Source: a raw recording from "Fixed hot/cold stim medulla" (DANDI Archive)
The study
Live zebrafish larvae were imaged by two-photon microscopy while the water flowing past them was warmed and cooled, to ask how neurons of the medulla represent hot and cold. Optical planes were recorded one after another, each during its own run of the same roughly 18 min temperature sequence.

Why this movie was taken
It is one plane (index 7) of several from fish 85, 6 days old, nac -/-; Elavl3-H2B:GCaMP6s; it was not chosen for what it shows. The field is aimed at the medulla but can include neighbouring regions. H2B:GCaMP6s is nuclear: each small spot is a nucleus, brighter when its neuron is active. One grey panel, 0-1068 s, 171 frames, each a 6.3 s average (15 raw frames), so faster events are blurred. Pixels 0.893 µm; 1.3 px smoothing; fixed contrast, gamma 0.75; no motion or bleaching correction; focus may drift; orientation may be rotated or mirrored. Approximate temperatures (°C): 24.7 at 0 s; 18.3 by 77 s; 25.3 by 102; 24.0 by 135; 31.1 by 161; 28.7 by 194; 34.1 by 225; 31.9 by 319; 18.0 by 412, held to 497; 25.1 by 540, held to 625; 32.8 by 669, held to 744; 25.4 by 805; 23.9 by 870; 18.0 by 920, held to 970; 29.0 by 1005; 25.2 by 1050; 30.3 at 1068.

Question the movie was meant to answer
Does the fluorescence of nuclei in this plane change with water temperature, and if so where and when?

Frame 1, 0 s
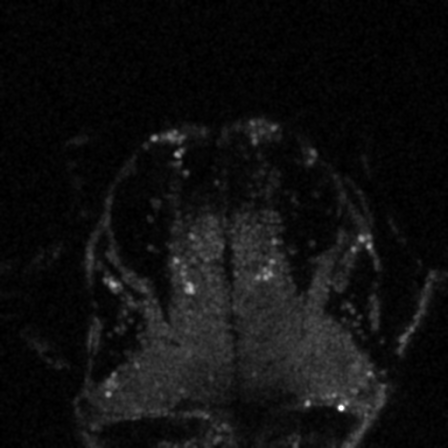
This brain belongs to a 6-day-old larva, and nearly every neuron carries GCaMP6s in its nucleus, so calcium entering during firing brightens the nucleus after a delay of seconds. The halves mirror each other across a thin midline gap. Densely packed nuclei form two medial columns that spread into a broad, dense band, flanked by dark zones with few nuclei, probably neuropil where axons and dendrites meet. This layout suits hindbrain, with medulla in the columns and perhaps cerebellum in the broad band, though one plane cannot settle it.

In larval zebrafish, trigeminal and other somatosensory neurons detect skin temperature and relay it to the hindbrain. Other work found hindbrain cells there that follow heat level, its rate of change, or cooling, and that feed circuits for swimming and turning. Cooling and warming will test which nuclei here do so.

At 24.7 °C, before the first cooling, most nuclei are dim. Brighter ones gather in roughly paired groups within the columns, at the narrow end and along the lateral margins. Their brightness could mean ongoing firing, a response to scan onset or strong expression; only change over time can separate these. Temperature also alters GCaMP itself, so local, selective changes will be more convincing than uniform ones.

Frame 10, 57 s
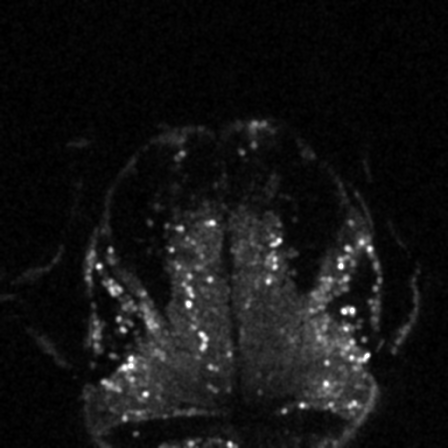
Cooling is accompanied by strong, selective recruitment of neurons. A few nuclei in the columns and the lateral arm brighten by 19-25 s, and a close pair inside a lateral dark pocket climbs through 31-44 s, among the first strong responders. The largest jump comes by 50 s, near 21 °C, when many nuclei along both lateral margins and wings of the broad band light up. All of these remain bright at 57 s, with the water still cooling toward 18 °C. Chains of nuclei in the columns join in, more fully on one side of the midline.

The dense nuclei near the midline stay dim, so a direct effect of cold on GCaMP cannot explain the pattern. Sustained firing driven by cold input probably does, with different thresholds or slow nuclear calcium build-up staggering the onsets. Arousal or swimming could also contribute, and cold level cannot yet be separated from cooling rate. The tissue shifted between 0 and 13 s, so the fading of some initially bright nuclei may be a change of focal plane.

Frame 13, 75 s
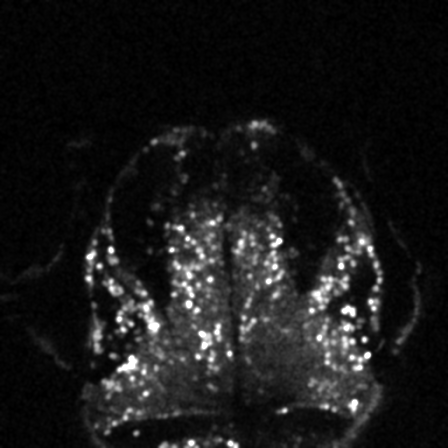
As the water nears its coldest point, about 18 °C, cold recruitment spreads from the lateral margins into the medial columns. A few column nuclei join by 63 s, the largest step comes by 69 s, and many are brighter still at 75 s. Nuclei on both sides of the midline now respond, including a row beside it, so the earlier statement that midline nuclei stay dim holds only for the centre of the broad band.

Most early responders, such as the pair in the lateral pocket, stay bright while new neighbours join. This layering suits neurons with graded cold thresholds, or slow integration and recurrent excitation that pass activity inward; swimming or arousal could also contribute.

A few nuclei in the wing of the broad band instead fade after 57 s while cooling continues. They may be adapting or signalling change, though a small focal shift could also hide them. Rewarming should show whether the newly active cells follow cold itself.

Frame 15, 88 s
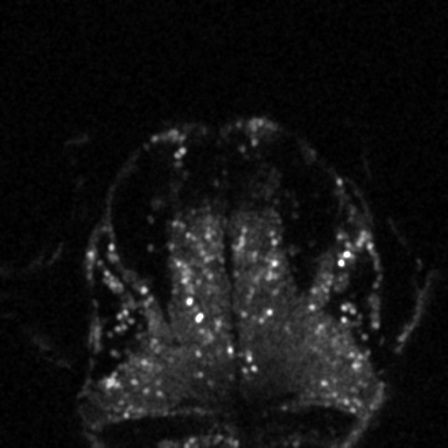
The cold-recruited population is shutting down as the water turns from its coldest point back toward about 21 °C. Many nuclei in both lateral arms, the wings of the broad band and the medial columns have dimmed by 82 s, and the strongly bright area has already fallen by nearly half; by 88 s most are dim. With slow nuclear calcium clearance, their firing probably dropped soon after the reversal. At 82 s the water was probably still near 19-20 °C, about as cold as when many of these cells lit up, so a pure cold-level code fits poorly. Sensitivity to cooling rate, adaptation or warming-driven inhibition could explain the early decline.

A minority behaves differently. A cluster in one lateral arm stays bright, and a small cluster beside the midline in the broad band, barely visible at 75 s, brightens through 82 and 88 s. At the base of both columns, a few nuclei at mirror positions also brighten steeply by 88 s. These may be warming-responsive or rebound cells. The tissue shifted slightly by 88 s, so some losses and gains may reflect focus.

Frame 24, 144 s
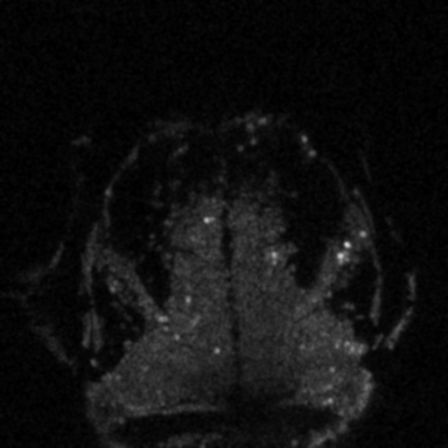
The cold-driven population falls almost silent once the water is back near 25 °C. Most nuclei in the columns, arms and wings have already dimmed by 101 s, leaving a sparse active set, so their firing needs cold or cooling and does not simply persist as arousal.

Paired neurons at mirror positions in the two columns outlast them. Lit since early rewarming, they shine until 107 s, then fade from 113 s as rewarming gives way to slow cooling. Matched sides and timing suggest a warming or rebound signal with slow nuclear calcium decay. A group in one lateral arm behaves similarly but later: one of its cells dips at 94 s, rises as the water warms, peaks at 107-119 s and weakens slowly through 144 s, while a neighbour bright since the cooling only declines. The other arm holds a fainter counterpart. Some of these cells therefore probably report warming, although the group also brightened early in the first cooling. The midline cluster proposed earlier as warming-responsive is nearly gone by 107 s, so it was at most transient.

Tissue outlines change from about 113 s, so new bright nuclei flanking the midline may have moved into focus. By 144 s, early in the next warming, no broad heat recruitment is visible.

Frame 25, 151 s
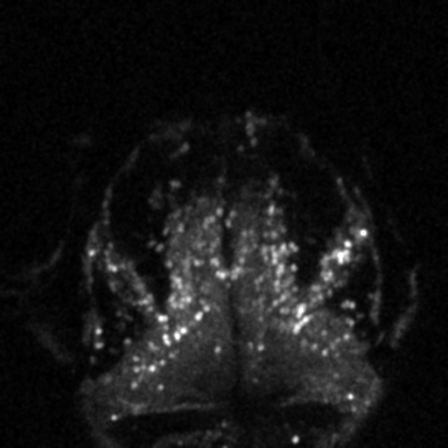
A large population of neurons lights up abruptly during warming: within one 6 s average, as the water passes roughly 28 °C, nuclei brighten on both sides in the medial columns and lateral arms. An oblique row where one column meets the broad band, and paired clusters at the end of the midline gap, are among the brightest. The centre of the broad band again stays mostly dim, so a direct temperature effect on GCaMP does not explain the pattern.

Cold recruitment built up over tens of seconds, but this cooling was also slower. Warming from 18 to 25 °C was about as fast as now without comparable recruitment, so heat level or a threshold probably matters alongside rate. Synchronous onset could also reflect a swim or arousal command triggered by heat. The midline gap shortens within this same average and some bright nuclei look elongated, so the brain probably moved, and a brief change of focal plane may supply part of the rise. Persistence as heating continues should help separate a sustained heat signal from a brief motor burst.

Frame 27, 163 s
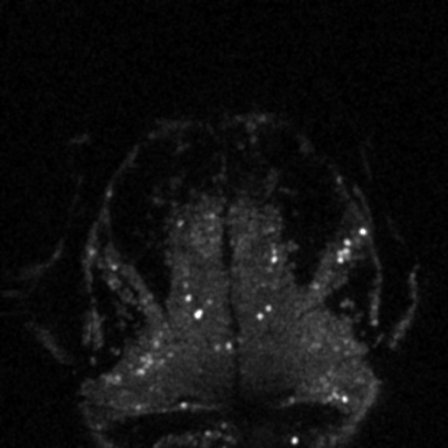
The abrupt, widespread activity does not last as the water keeps warming: most nuclei in the columns and arms have dimmed by 157 s, near 30 °C, and more by 163 s, just past the 31 °C peak. A sustained heat-level signal therefore does not explain it; a brief heat-triggered arousal or swim command fits better, though no movement is measured here. Nuclear GCaMP6s usually clears over many seconds, and the midline gap has lengthened again, so a change of focal plane probably contributed to both the sudden rise and this fall.

A small set now stands out. Mirror-placed pairs in the two columns, hard to pick out among the active cells at 151 s, are bright at 157 and 163 s, where the matched cells outlasted the first rewarming. The lateral-arm group that brightened in that rewarming is bright again too. Their joint return during warming supports a warming-related role. The brain sits much as it did at 107 s, which helps to match the cells but means that this position may also favour them.

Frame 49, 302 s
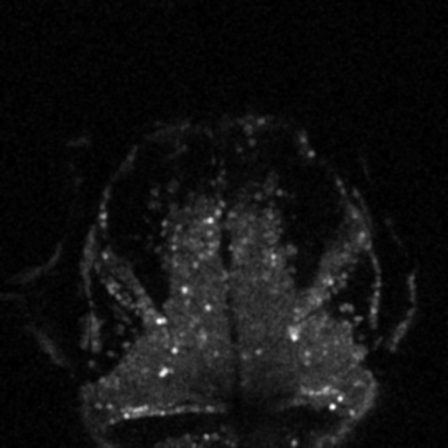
A second, hotter exposure triggers another brief burst and then recruits a small set of neurons slowly and lastingly. Activity is nearly silent at 188 s, as the water eases toward 28.7 °C, and begins to rise by 207 s. At 214 s, near 33.5 °C, column, arm, junction and wing nuclei on both sides brighten together, and most have faded by 226 s. One member of the mirror-placed pairs flares at 214-220 s while its partners respond weakly, keeping a warming role possible.

Compact clusters where each lateral arm joins the broad band follow a different course. They rise from 232 s, just past the 34 °C peak, are strong by 245-251 s and remain bright at 302 s, near 32 °C. This lag suits neurons that integrate prolonged heat, perhaps through recurrent excitation. Shorter column bursts at 264 s, stronger on one side, and at 295 s ride on top, and a more medial group joins briefly at 276 s; swimming or arousal could drive these.

Outlines and visible nuclei change between 188 and 232 s, so focus may explain part of the early rise, less so the later clusters. The lateral-arm group, dim at 188 s, joins the 214 s burst and then fades in sustained heat.

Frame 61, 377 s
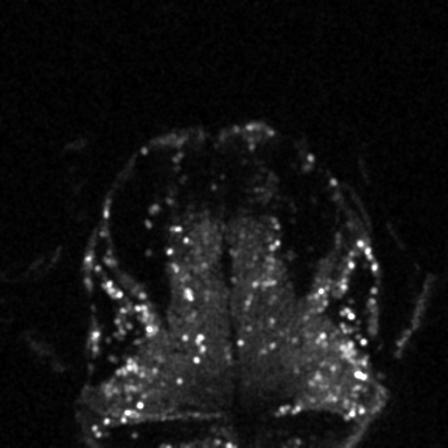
Cooling from the hot plateau swaps one active population for another. The heat-associated clusters where the arms join the broad band stay bright through 339 s, fade by 352 s and are almost gone by 364 s, consistent with heat-maintained firing ending as the water cools. Meanwhile, a few column nuclei on both sides brighten by 339 s, near 29 °C, and strengthen by 352 s. Lateral arms and wings follow strongly by 364 and 377 s, as the water passes from roughly 25 to 23 °C, while the centre of the broad band stays mostly dim.

The lateral-pocket nuclei brighten again, suggesting that part of the first cooling response is repeatable. Recruitment now begins well above the first exposure's starting temperature, which weakens my earlier proposal of fixed cold thresholds. These neurons probably detect cooling or a drop relative to recent temperature, although swimming or arousal could add to it. Arm outlines shift by 377 s, so focus may exaggerate some late gains.

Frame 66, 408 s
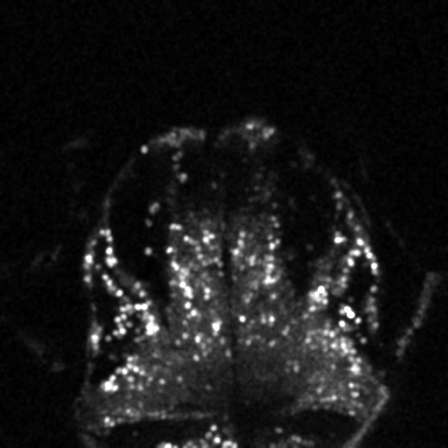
Continued cooling carries activity inward from the arms and wings to the medial columns, repeating the order seen in the first cooling. A few column nuclei strengthen by 390 s, filling gathers pace from 396 s near 20 °C, and both columns are densely active and still gaining at 402 and 408 s, close to 18.6 °C. Arm and lateral-pocket neurons mostly stay bright or strengthen, while the centre of the broad band remains dim.

The columns also filled in near 19-20 °C the first time, although that cooling was slower and started about 7 °C lower. This match partly revives cold thresholds for column neurons, which I had discounted too broadly at 377 s; arms and wings, recruited earlier this time, better fit a cooling or relative signal. Slow integration or arousal remains possible.

Several wing and band-edge nuclei fade again during cooling, perhaps adapting, though tissue nearby shifts. The coming hold at 18 °C should separate cold level from cooling rate.

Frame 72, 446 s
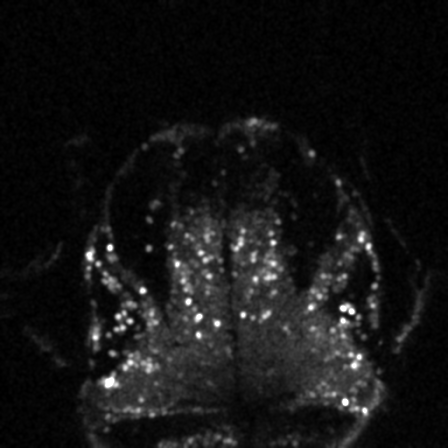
With the water now held at about 18 °C, the cold-activated population splits into neurons that adapt and neurons that keep firing. The clusters where both lateral arms join the broad band fade from about 421 s and are much weaker by 446 s, and many column and arm nuclei dim more gradually. These cells probably signal cooling itself, or adapt to steady cold.

Others persist more than 30 s after cooling ended, probably too long for slow nuclear calcium clearance alone: much of the lateral-pocket group, part of the wing margin, and a sparse set at the base of both columns. One column-base nucleus reaches full brightness only by 433 s, about 20 s into the hold, where one of the mirror-placed cells glowed during rewarming; if it is that cell, prolonged cold recruits it as well as warming. The persistent cells better fit a tonic cold-level signal, though lasting arousal could also sustain them.

The decline is slower than the sharp fall at 88 s, so rewarming probably helped silence these neurons then, through lost cold drive or active inhibition. Tissue outlines drift slowly, so focus may contribute to some losses and to the nuclei newly bright at one wing edge.

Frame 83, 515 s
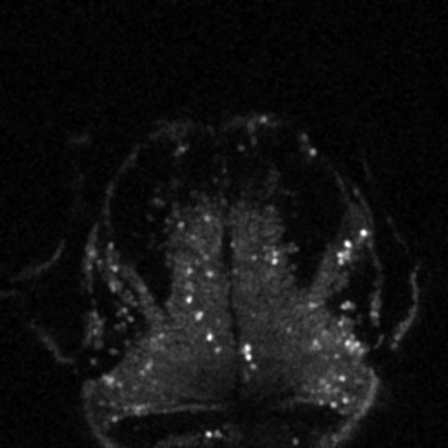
A surge of activity interrupts adaptation to the cold. Column, arm, wing and most pocket neurons keep dimming to 471 s, but at 484 s, with the water steady near 18 °C, nuclei in both columns, the arms, the wings and the pockets brighten together and then fade over about 20 s. The outlines are stable, so this is real recruitment, and it re-engages largely the cells that cooling recruited. Swimming, arousal or recurrent excitation acting on cold-primed neurons probably drives it.

A close pair in one lateral pocket dips near 465 s, brightens again and is still bright at 496-503 s, which supports a tonic cold component there; other pocket cells weaken more. Rewarming then silences both sets: by 515 s, near 21 °C, the pocket nuclei are much dimmer and the columns sparse, fitting lost cold drive or active inhibition.

A cluster beside the midline in the broad band emerges at 484-490 s, grows by 503 s and stays bright at 515 s, much like the cluster seen at the first rewarming. Its onset before the nominal warming leaves late cold activity or arousal possible. Neurons on the opposite side peak at 484 s and fade sooner. Several cells in one lateral arm brighten by 515 s, probably warming-responsive.

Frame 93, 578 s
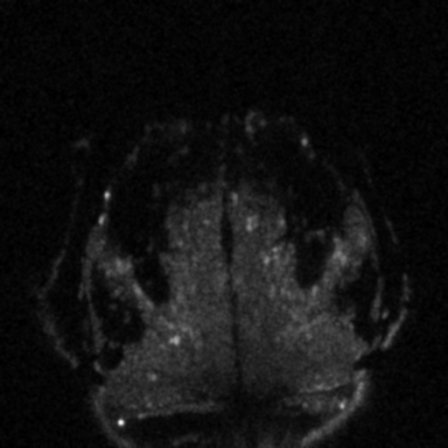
Rewarming recruits a small, bilateral set of neurons while the last cold-active cells fall silent. By 528 s, near 23 °C, the cluster in one lateral arm is at its brightest, with a counterpart in the other arm still growing, while pocket and wing neurons have faded. A pair at the base of one column lights up by 528 s, opposite cells in the other column that had stayed partly active since the cold hold. Both sides persist at 534 s, weaken at 540 s and are gone by 547 s, as warming ends. Mirror-placed pairs also stood out during the first rewarming and the warming to 31 °C, so their link with warming is recurring, although cold engages some of them too.

The midline cluster fades from about 515-521 s, before warming ends, so it fits a transient cold-to-warm response. The arm cluster fades more slowly, into the 25 °C hold, consistent with lost warming drive plus slow calcium clearance. Tissue outlines change at 547 s, however, so focus may sharpen these losses.

At 578 s, diffuse brightening appears in both arms and columns without a temperature change; smeared nuclei suggest movement or a focal shift, possibly with spontaneous arousal.

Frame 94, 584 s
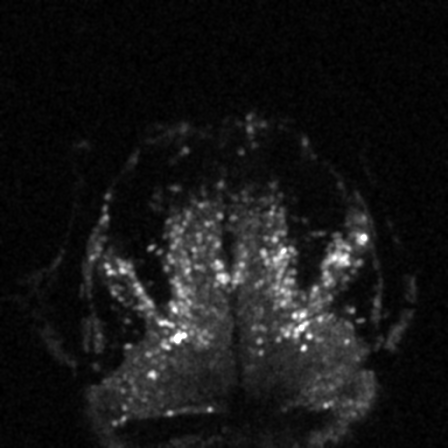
A large, bilateral population of neurons fires together while the water is held near 25 °C, so no temperature step explains it. Within one average, nuclei light up through both medial columns, both lateral arms and the junctions where the arms meet the broad band, while the band's centre stays mostly dim. The smeared tissue at 578 s was probably the larva moving, so this looks like a spontaneous swim or struggle, with motor, sensory-feedback or arousal signals reaching the hindbrain and nuclear calcium rising seconds later.

The oblique row at one column base and the paired clusters at the end of the midline gap recall the burst at 151 s, which favours a motor or arousal command there over a direct heat code. A close pair in one lateral pocket also brightens; if these are the earlier cold-active cells, they are not purely cold-selective. The midline gap has shortened, so a focal shift also contributes, and movement itself was not measured.

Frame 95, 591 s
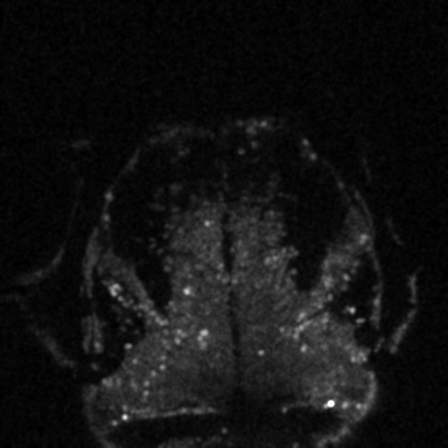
The widespread activity is gone within one average, while the water is still held near 25 °C. Nuclei across both columns and arms fall almost to background, yet nuclear GCaMP6s normally takes several seconds or more to clear, and the surge at 484 s, in stable tissue, took about 20 s to fade. Firing that simply stopped would probably leave more residual signal. The midline gap is again a long, narrow slit and the arms have changed outline, so the brain probably passed briefly through another focal plane, then settled in a position different from that before the event. My 584 s note therefore put too much weight on simultaneous recruitment; a real swim- or arousal-linked burst may still have accompanied the movement, but its size cannot be read here.

A sparse set remains: nuclei along the outer edge of one arm, single cells in a column and wing margin, and a small cluster at the base of one column. The midline cluster in the broad band stays dim, so it did not take part. One nucleus of the lateral-pocket pair is still as bright as at 584 s, while its partner stays near background, so part of this cold-responsive pair can be active without cold.

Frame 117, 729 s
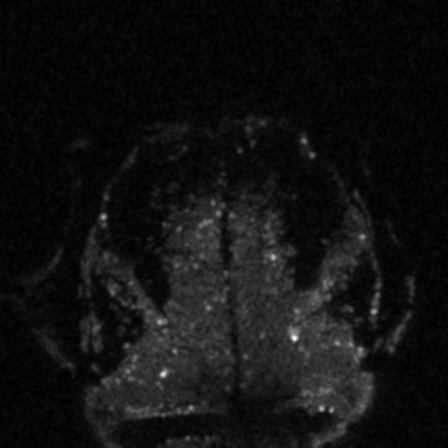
Sustained heat again recruits neurons where a lateral arm joins the broad band, only after a long delay. The activity left at 591 s drains away during the 25 °C hold, leaving the columns and band almost silent at 635 s, near 27 °C and already warming. Arm cells on both sides brighten first, at 641-647 s. At 653 s, near 32 °C, many column, arm and junction nuclei light up on both sides, with cells beside the midline, but most have dimmed by 660 s and more by 685 s. The outlines change only modestly around this burst, which favours a heat-triggered swim or arousal command over a focus change.

The junction cluster is still dim at 685 s, clear by 704 s and brighter at 729 s, with the water steady near 32.5 °C. Its counterpart on the other side is weaker. The first hot exposure produced a similar lag after its peak, and the outlines are now fairly stable, so this is the best evidence yet for slow integration of lasting heat, perhaps through recurrent excitation. Because the temperature is hardly falling this time, slow cooling is not needed to recruit these cells.

The arm's outer-edge group weakens, and the column-base cluster seen at 591 s has gone before warming.

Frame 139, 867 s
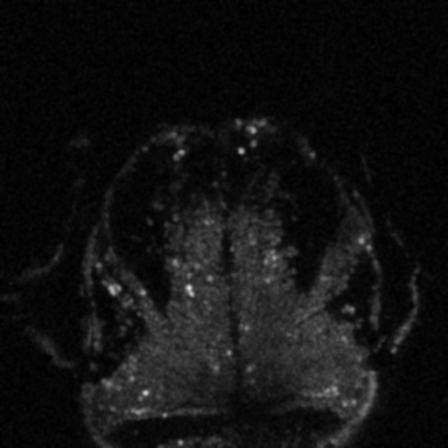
Fast cooling from the hot plateau again swaps heat-driven for cooling-driven activity. The junction cluster stays bright to 766 s, weakens from 773 s near 29 °C and is gone by 792 s, fitting lost heat drive. A few column, arm-tip and band-edge neurons brighten by 773 s, and a modest set follows by 798 s, near 26 °C, mainly in one arm and one wing with scattered column and pocket cells. This is far fewer than deep cooling recruited before.

Most are dim again by 823 s, although the water is now colder, about 25 °C, and still cooling slowly. That favours sensitivity to cooling rate, or rapid adaptation, over a fixed cold threshold for this majority; arousal could contribute. Pocket neurons also fall back to baseline by about 840 s, so slow cooling near 24 °C is not enough to drive them; one begins to brighten again only at 867 s.

A minority persists: a close pair in one column and a small cluster on the pocket-facing edge of one arm still glow at 867 s, as they did at the start of the recording at a similar temperature, while an arm-tip pair and a transverse row of column nuclei fade slowly. Arm and junction outlines shift between 773 and 823 s, so focus may exaggerate some losses.

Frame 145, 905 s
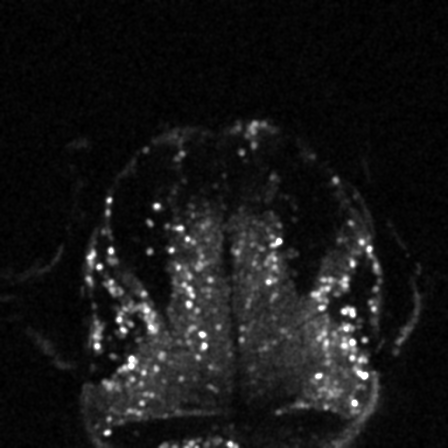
Renewed fast cooling from about 24 °C again recruits a large bilateral population. Wing neurons on one side and one of a close pocket pair lead at 873 s, just as fast cooling begins. By 886 s, near 22 °C, arm and wing nuclei on both sides and a few column nuclei have joined, and arms, pockets, wing margins and the outer rim strengthen progressively to 905 s, near 20 °C. The band's centre stays mostly dim, and the midline gap and outlines are stable, so focus explains little of this growth.

Slow cooling through similar starting temperatures left most of these cells quiet, which supports sensitivity to cooling rate, with accumulating cold drive, slow integration or arousal adding to the build-up. The pocket pair was near baseline during the slow cooling and responds within seconds of the faster one, so it reports cooling as well as cold.

The columns are still only partly filled at 905 s, which keeps a threshold near 19-20 °C possible for most of them, although a few respond earlier. Neurons around the arm junctions also light up, but the heat-linked cluster at the better-matched junction stays dim, so heat- and cold-responsive cells probably sit side by side there.

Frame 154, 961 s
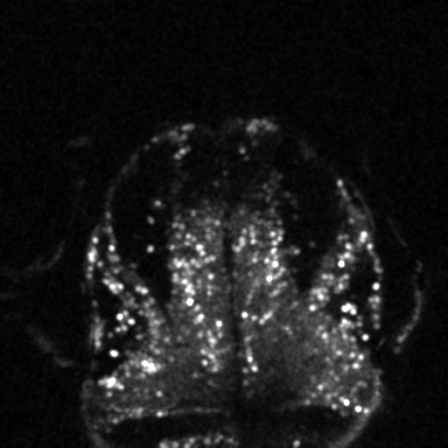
Cold drive again spreads inward and then partly adapts. The columns fill on both sides by 917 s, near 18.4 °C, a third repeat of the arms-then-columns order, so most column cells need deep or accumulated cold even though a few joined earlier. Once the water holds at 18 °C, from about 920 s, many column, junction and wing nuclei dim through 930-955 s, as expected of neurons that signal cooling or adapt. Pocket neurons stay bright throughout, supporting a tonic cold component.

A small group beside the midline in the broad band emerges at 930-942 s and strengthens by 955 s, well before rewarming. If these are the earlier midline cells, my cold-to-warm reading was wrong; delayed recruitment by sustained cold fits better.

By 961 s many column and wing nuclei brighten together, including both column bases, without a temperature step. Outlines are largely stable, so arousal, swimming or recurrent activity during cold probably contributes; column cells also rebrightened during the previous cold hold.

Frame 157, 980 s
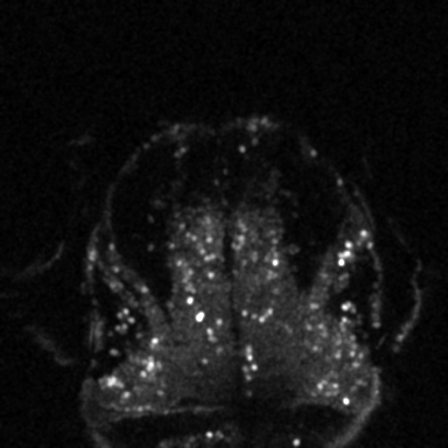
Rewarming is shutting down the cold-active population while sparing a small, selective set. Many arm and column nuclei already dim by 967 s, before the nominal end of the 18 °C hold, so the surge at 961 s was brief and probably arousal- or swim-linked. Pocket neurons mostly stay bright until about 967 s, then fade on both sides by 980 s, near 19-20 °C. This is the second time that the end of a cold hold has silenced them, supporting tonic cold drive that is lost or actively inhibited.

Against this decline, a nucleus in one column is at full brightness from 967 s and stays there, as do cells near the tip of one arm, where warming-associated cells also appeared at 515 s. Both had climbed around the 955-961 s surge, before the water warmed, so late cold or arousal can switch them on; what sets them apart is that they keep firing while other cold-active cells stop, and warming or rebound drive could sustain them. Neighbouring column cells brighten only until 974 s, then weaken. The midline group persists into rewarming as before, so cold recruits it but its activity, or slow nuclear calcium, outlasts the cold.

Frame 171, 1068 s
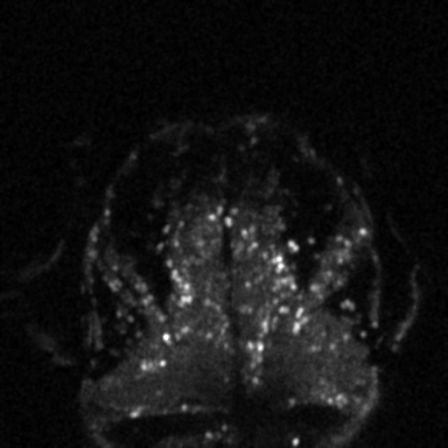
The mirror-placed column pairs again outlast the cold: both sides are bright at 993 s, near 25 °C, one side is already fading by 1011 s just after the water reaches 29 °C, and neither pair stands out by 1024 s. One side had been bright since the cold hold, but the other weakens by 980 s and climbs again as the water warms, which points to a warming or rebound signal added to cold drive. The tissue slides several micrometres during this rewarming, although its outlines otherwise hold. Most cold-active neurons, including the midline group, are nearly silent by 1011 s, and the arm-tip cells decline more slowly.

Slow cooling to 25 °C recruits little. Smeared column and junction nuclei at 1024 s suggest movement, and a band-edge group glows briefly at 1037 s before near-silence at 1055 s.

Renewed fast warming to 30 °C then lights up both columns, arms and junctions. The pattern closely matches the burst at 653 s, midline cells included, and resembles the one at 151 s less. Recurrence of nearly the same set in similarly placed tissue favours a heat-triggered arousal or swim command. The midline cells brighten too, so cold is not their only drive. The recording ends before persistence can be tested.

